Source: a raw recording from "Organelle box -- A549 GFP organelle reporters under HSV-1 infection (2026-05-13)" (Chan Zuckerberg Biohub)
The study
Live A549 human lung adenocarcinoma cells, each well carrying one of eight GFP-tagged organelle markers, are filmed uninfected or with mCherry-tagged herpes simplex virus 1 (HSV-1) at MOI 3, as a collection of organelle images during infection.

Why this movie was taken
It is one of 16 infected fields of the MAP4 marker (well C2); 8 uninfected fields (well D2) are the control. It was not chosen for what it shows and may be uneventful. Four panels show one field: top left, GFP-MAP4, marking microtubules (maximum projection, which may not span the cells' whole depth); top right, label-free phase, one plane; bottom left, the virus's mCherry, which fills infected cells, one plane; bottom right, Hoechst (DNA), one plane. Spinning-disk confocal, 0.352 µm per pixel. Eight frames, at 0, 3, 6, 9, 12, 15, 18 and 21 h after virus was added; cells can move, divide or detach unseen between frames. Fluorescence is shown at gamma 0.7 with fixed contrast, and the brightest parts can saturate. Bleaching, drift and focus are uncorrected. Fields of one well may overlap and are not independent replicates.

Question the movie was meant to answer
Over 21 h after HSV-1 is added, do the microtubule marker, cell shape, DNA stain and viral mCherry signal change, and if so when and in which cells?

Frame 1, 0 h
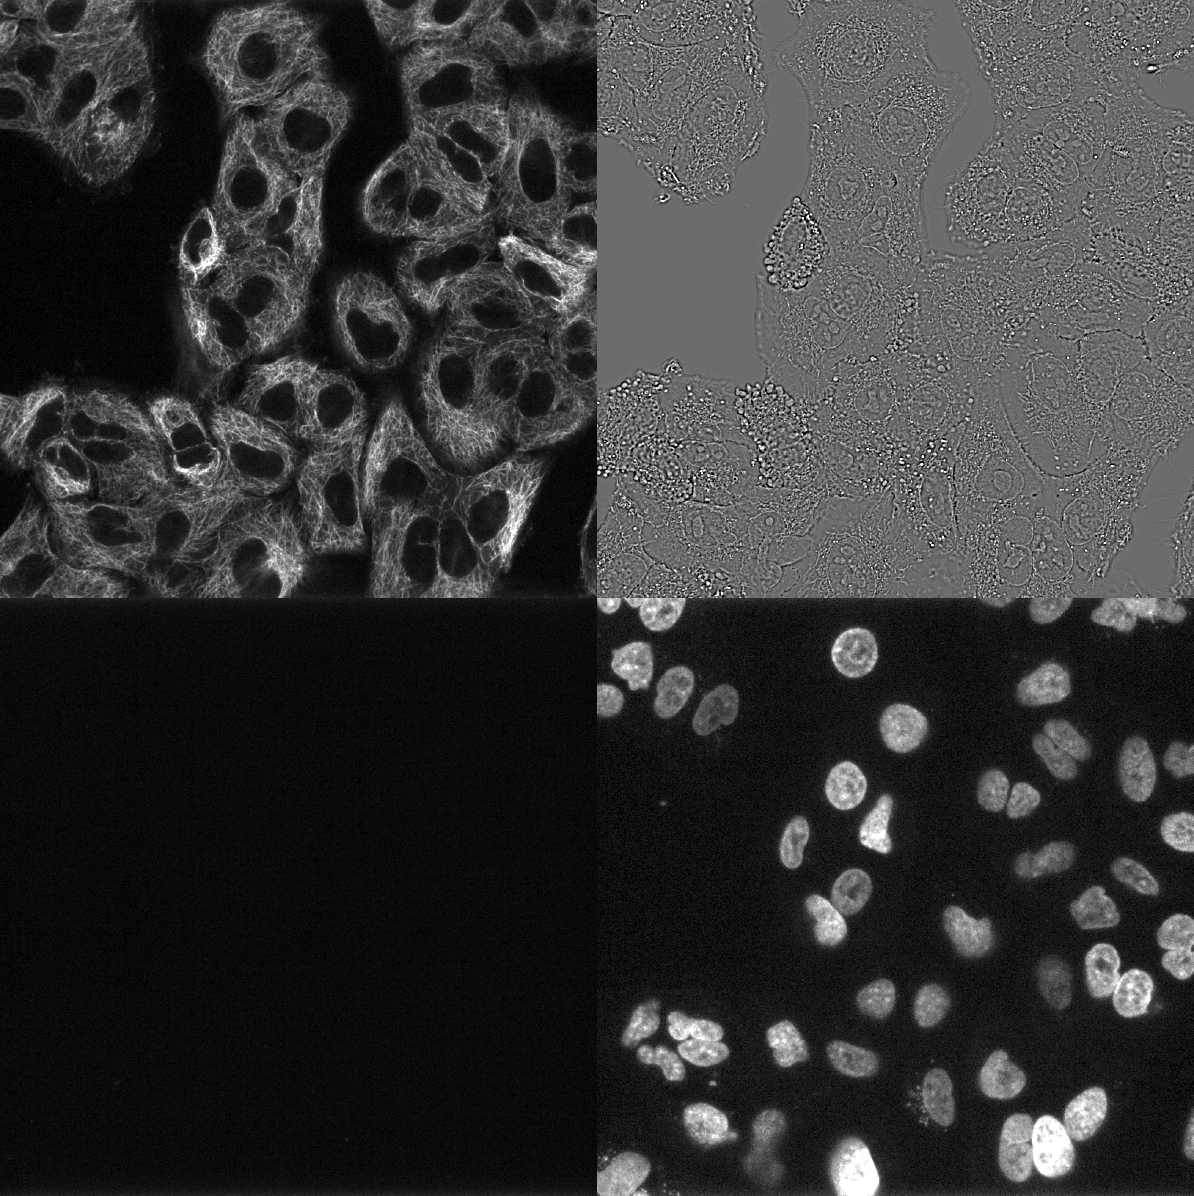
These A549 cells are lung epithelial cells growing in islands, and their interphase microtubules support cell shape and carry organelles and vesicles. MAP4 binds along the microtubule lattice and stabilises it, so GFP-MAP4 reports both where microtubules lie and how much MAP4 coats them. From other work, incoming HSV-1 capsids ride dynein along these tracks to the nucleus, where viral DNA is transcribed, replicated and packaged. The experiment asks whether, and in which cells, that takeover alters the microtubules, cell shape and DNA stain as viral mCherry appears.

At virus addition the network looks intact. Fine MAP4 filaments fill the cytoplasm, curve around the nuclei and reach the cell margins, with no single dominant aster in most cells. MAP4 is excluded from nuclei, some of which are lobed or paired, with thin filament strands running between the lobes. Most cells are flat and in contact with neighbours, but a few are already compact, granular in phase and brightly MAP4-labelled, so rounding alone will not prove infection. The Hoechst-stained nuclei look like interphase, with textured chromatin and dark, probably nucleolar, areas; I see no clear spindle. mCherry is at background, as expected before viral gene expression, and says nothing yet about which cells virus will enter.

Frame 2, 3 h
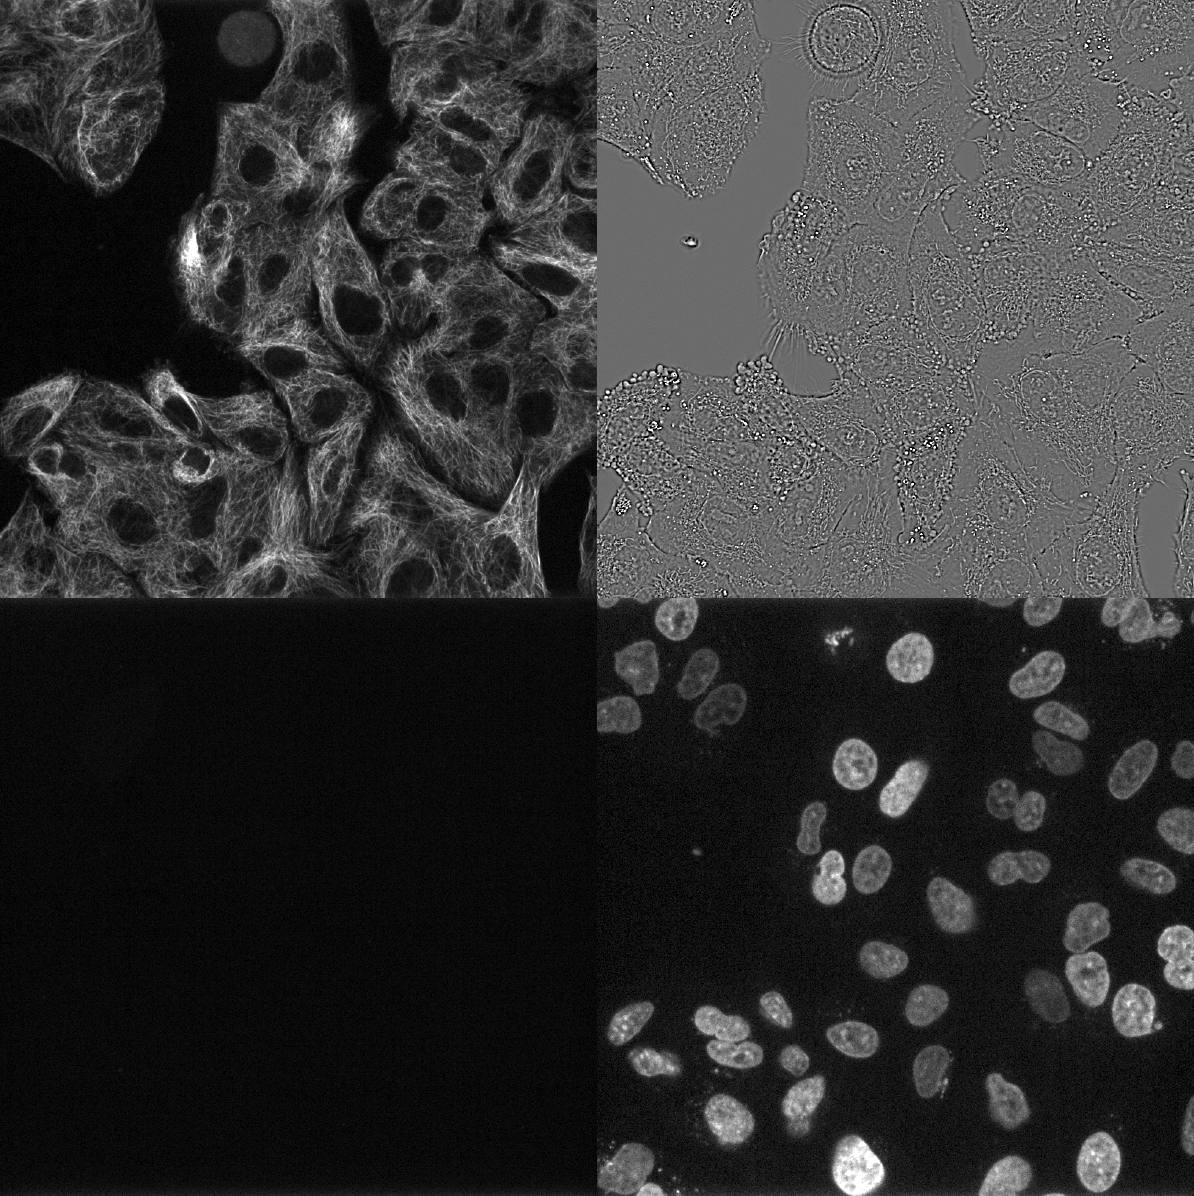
The cells keep moving and remodelling their island, with no viral takeover I can call yet. MAP4 still marks dense filaments reaching the cell margins. The previously isolated cell in the central gap now lies against its neighbours. The compact, granular cell at the left edge of the central strip has loosened its outline, though coarse vesicles and a dense MAP4 wedge remain there. Its compaction was thus probably partly reversible, supporting the caution about using rounding as an infection sign.

At the top, a cell has become a sphere tethered by retraction fibres, with a small, irregular Hoechst clump and dim, diffuse MAP4. This is probably mitotic rounding: a rounded metaphase cell in an uninfected field also shows diffuse MAP4 with no spindle in view, so the missing spindle is not abnormal in itself. Early cell death remains possible.

mCherry is at background apart from a barely detectable haze over one cell at the tip of the upper-left island. HSV-1 may already be transcribing early genes, but reporter protein has not clearly accumulated. Interphase nuclei remain textured. Their Hoechst has dropped by about a third, against about a fifth in uninfected fields, so bleaching or dye loss explains much of it.

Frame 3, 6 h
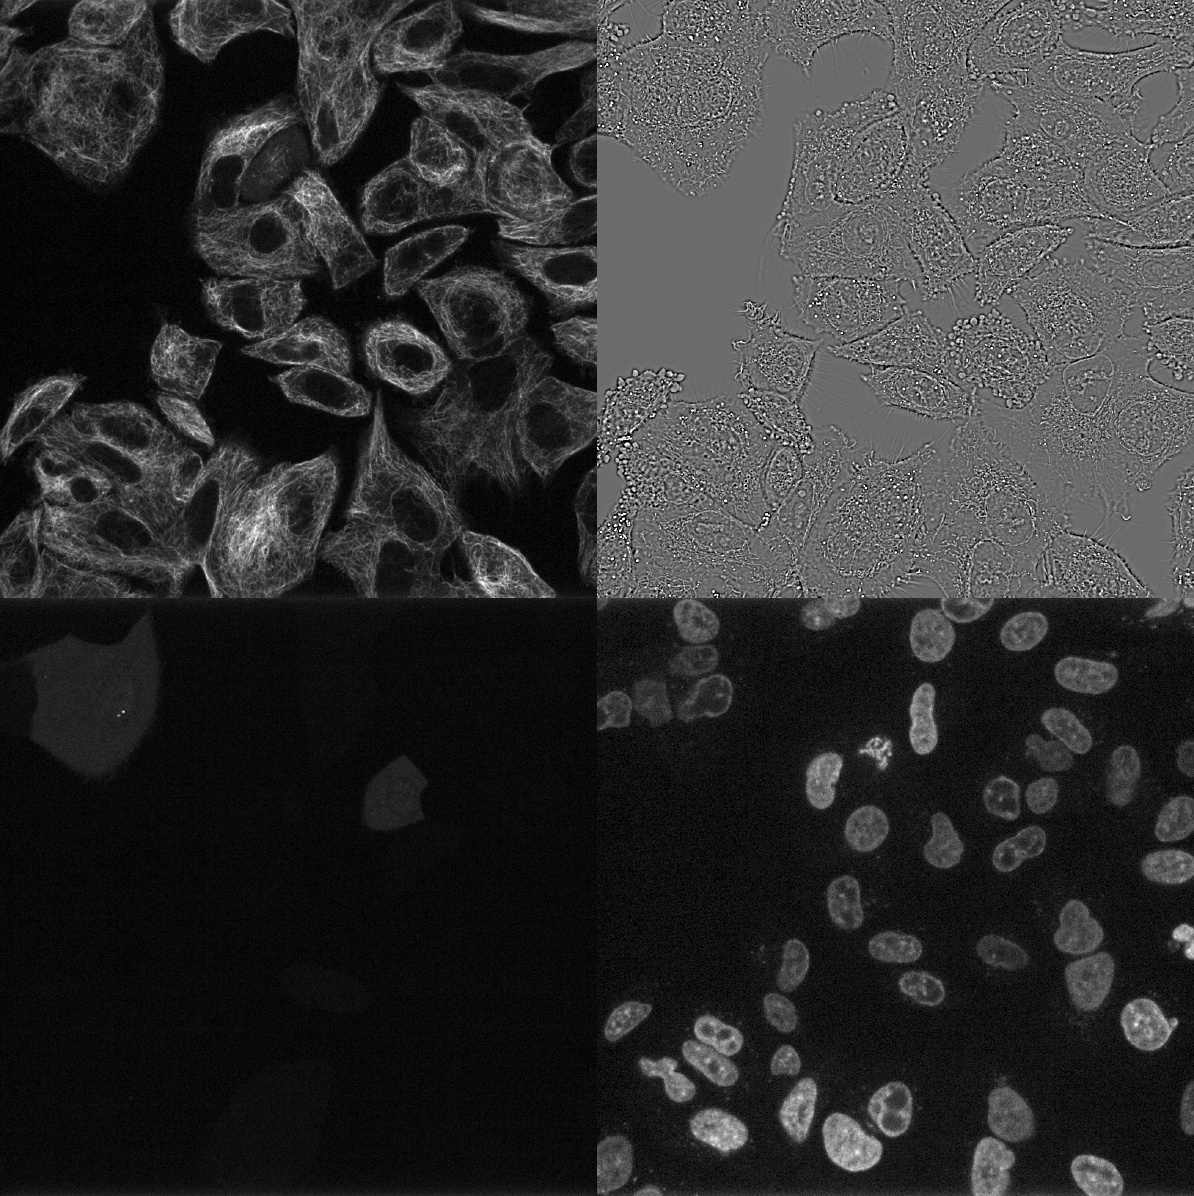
HSV-1 is now expressing its genes in some cells, probably remodelling their nuclei and perhaps already fusing neighbours. mCherry is clear in the large upper-left cell and in a polygonal cell right of centre; a few others show it only faintly. The upper-left compartment now evenly encloses at least three nuclei, where the 3 h haze covered only the tip cell. Fusion by viral glycoproteins would explain this, though an already multinucleate cell is possible.

In the polygonal cell, Hoechst has cleared from much of the nuclear interior and remains as a rim. Rims or large dark holes also appear in several faintly positive cells and in one lower-left cell still at mCherry background, as expected if replication compartments are pushing host chromatin outward; no viral DNA is labelled.

Many cells have retracted, mostly without visible mCherry. The area covered by MAP4 fell from 81% to 70% of the field, fell likewise in two other infected fields and rose in three uninfected ones, so retraction probably follows virus or inoculum exposure and precedes the reporter. MAP4 filaments persist even in positive cells.

A flattened cell with thread-like condensed chromatin and diffuse MAP4 may be the earlier sphere, about 40 µm away. If so, it has stayed condensed without dividing, which favours delay or arrest.

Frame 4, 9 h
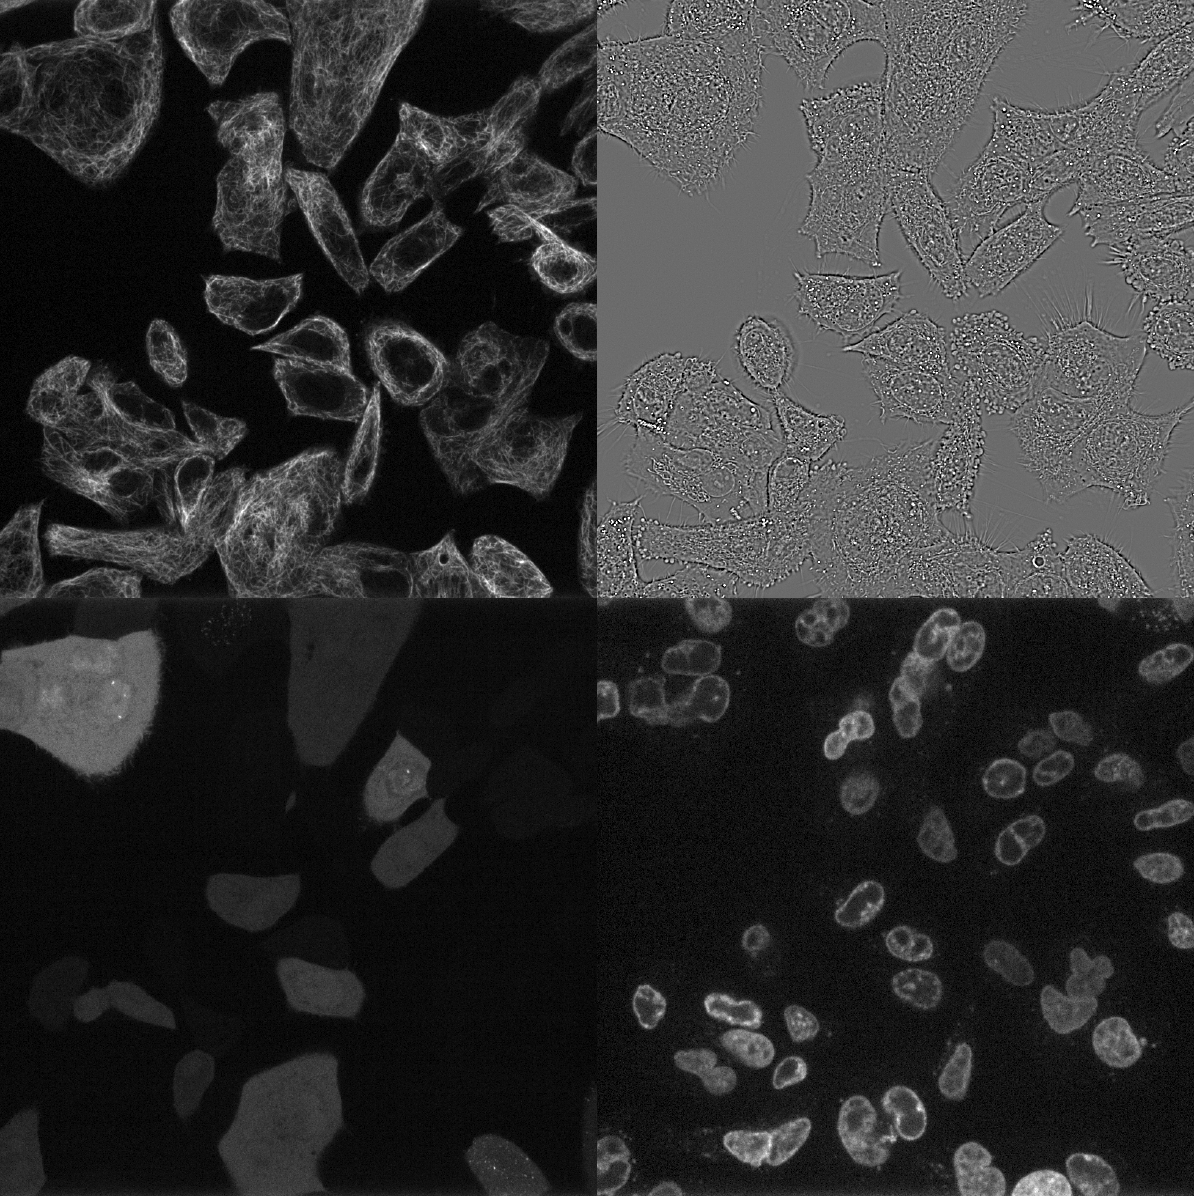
HSV-1 gene expression has advanced in many more cells. mCherry has risen strongly in the upper-left cell, where it is slightly brighter over nuclear areas, and is now clear in roughly a dozen others. This staggered onset probably reflects uneven genome activation; in other work at MOI 5, onset varied by more than 3 h between cells [PMC5671993]. Early spread cannot be excluded.

More nuclei now have Hoechst rims around cleared interiors, in bright and faint cells, strengthening the case for chromatin displacement by replication compartments. The large upper cell now holds a chain of at least four nuclei in one even mCherry compartment, against two seen at 6 h, so fusion is probably drawing neighbours in.

Infected cells keep their microtubules, but MAP4 is redistributing in some. In the upper-left cell the interior has dropped to about a third of the margin, from near equality at 6 h. In the isolated, trapezoid-shaped central cell MAP4 is sparse inside and concentrated along the edge. That cell was retracted and mCherry-dark at 6 h, so shape change can precede visible reporter. The nearby cell with a peripheral MAP4 ring remains dark, so rings alone do not identify infection.

The condensed chromatin is gone. A lobed nucleus nearby may be its product after mitotic slippage, but its identity is uncertain.

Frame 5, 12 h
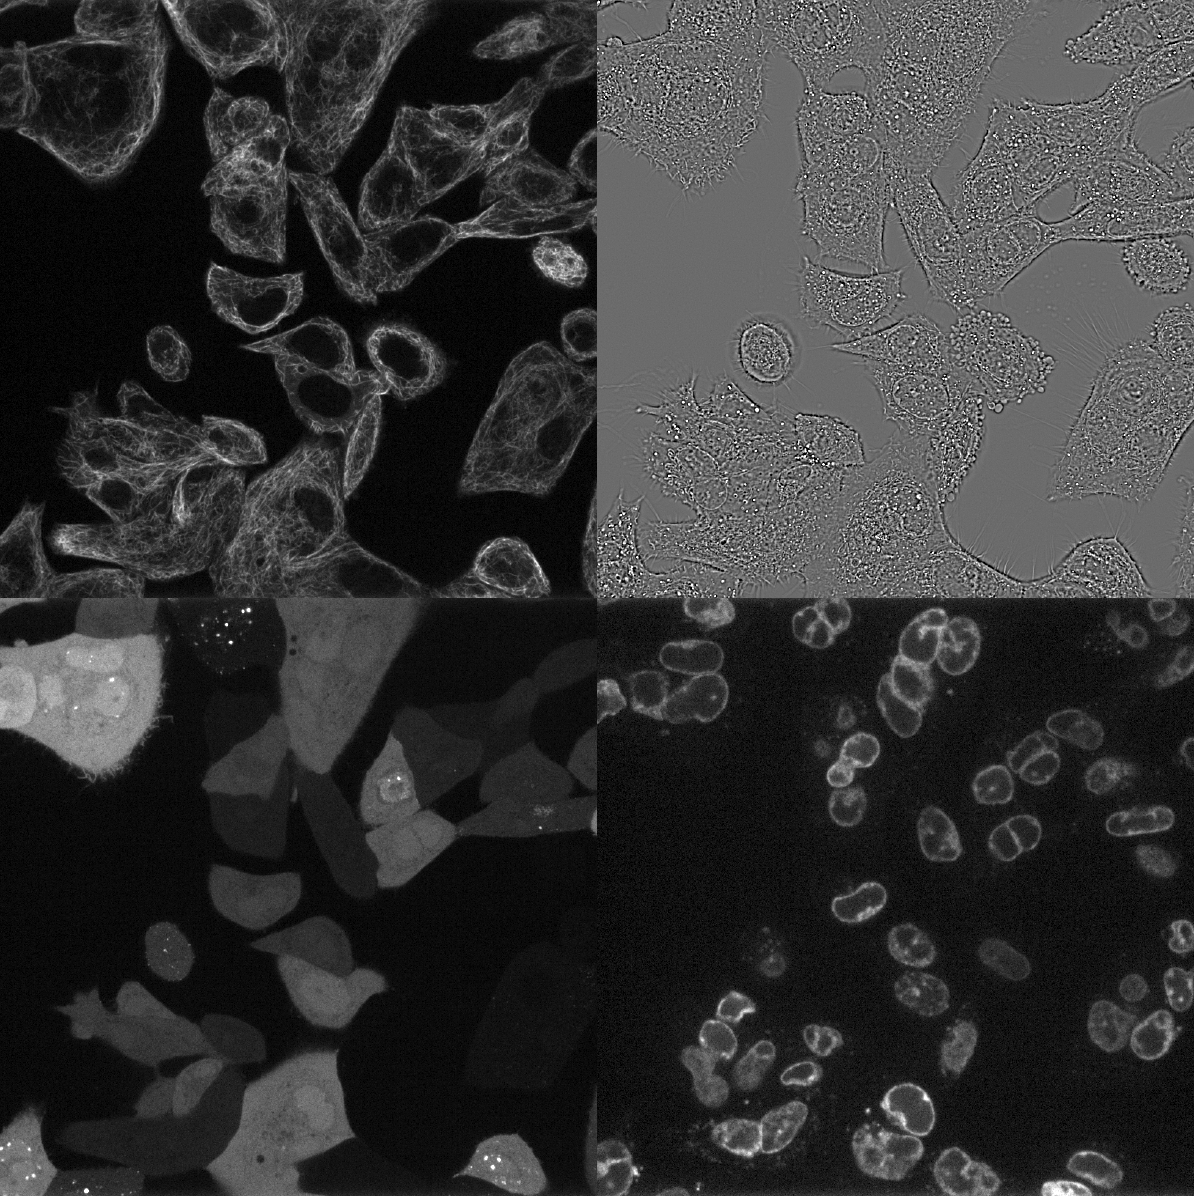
HSV-1 gene expression is now visible in most cells of the field, about 31 of 37 nuclei, and more of them are reorganising their microtubules and nuclei. mCherry is brighter in the early positives, newly visible across the upper island and clearly enriched in nuclei of the upper-left, polygonal and large lower-central cells. One upper cell has bright mCherry puncta with little diffuse signal, perhaps aggregates or lysosomal material.

Microtubules are already failing in the lower cell of the central pair: its cytoplasm has turned hazy with diffuse MAP4 and few filaments, and a small MAP4 ring has appeared at its upper border, though the nucleus still excludes MAP4. Elsewhere filaments shift rather than vanish. MAP4 has thinned further inside the upper-left cell, and the trapezoid-shaped cell is a nearly hollow, U-shaped band, perhaps pushed aside by swelling nuclei. The strongly positive lower-central cell keeps dense filaments, so mCherry level does not predict the remodelling.

On the right, cells separately outlined by MAP4 at 9 h now form one large outline with an even, faint mCherry level and at least two nuclei, another probable fusion.

The MAP4-ringed cell remains mCherry-dark with an even Hoechst stain, so its ring probably arises independently of infection. Retraction is not uniform: the rectangular cell below the polygonal one has respread.

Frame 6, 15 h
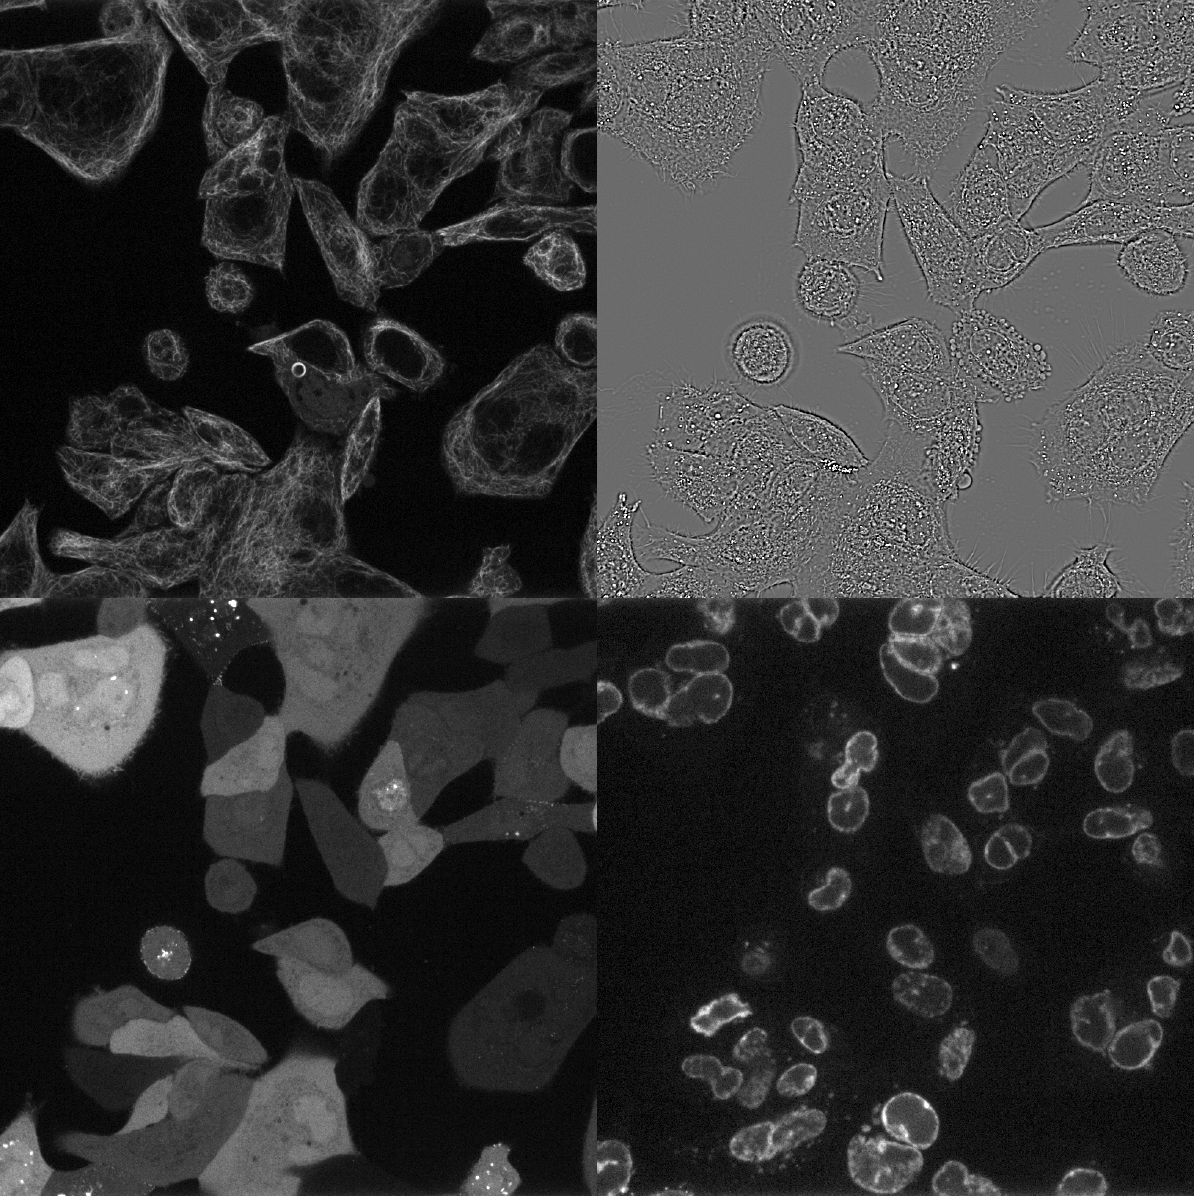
HSV-1 infection is now late enough in some cells for the barrier between nucleus and cytoplasm to fail after the microtubules. In the lower cell of the central pair, MAP4 was diffuse in the cytoplasm at 12 h but excluded from the nucleus; it now fills the nucleus at about the cytoplasmic level, while the Hoechst rim is still bounded. The small MAP4 ring at its upper border has brightened; its nature is unknown. Because mCherry is retained, gross leakage is unlikely. In Vero cells the viral protein ICP0 dismantles microtubules [PMC2882321], which may be what frees MAP4 here.

The rectangular, two-lobed-nucleus cell below the polygonal one is following: it has contracted, its filaments have dimmed, and MAP4 has risen inside the nucleus. The polygonal cell itself keeps its outline and filaments.

The trapezoid-shaped cell has rounded into a compact sphere with its filaments gathered inside, consistent with lost adhesion. The infected cell at the lower-right edge has shrunk too. Yet the brightly mCherry-positive lower-central cell keeps dense filaments beside a swollen, Hoechst-rimmed nucleus, so failure still does not track reporter level.

mCherry is now clear in the large right-hand cell and the compact cell above it, from late onset or spread. The MAP4-ringed cell remains dark.

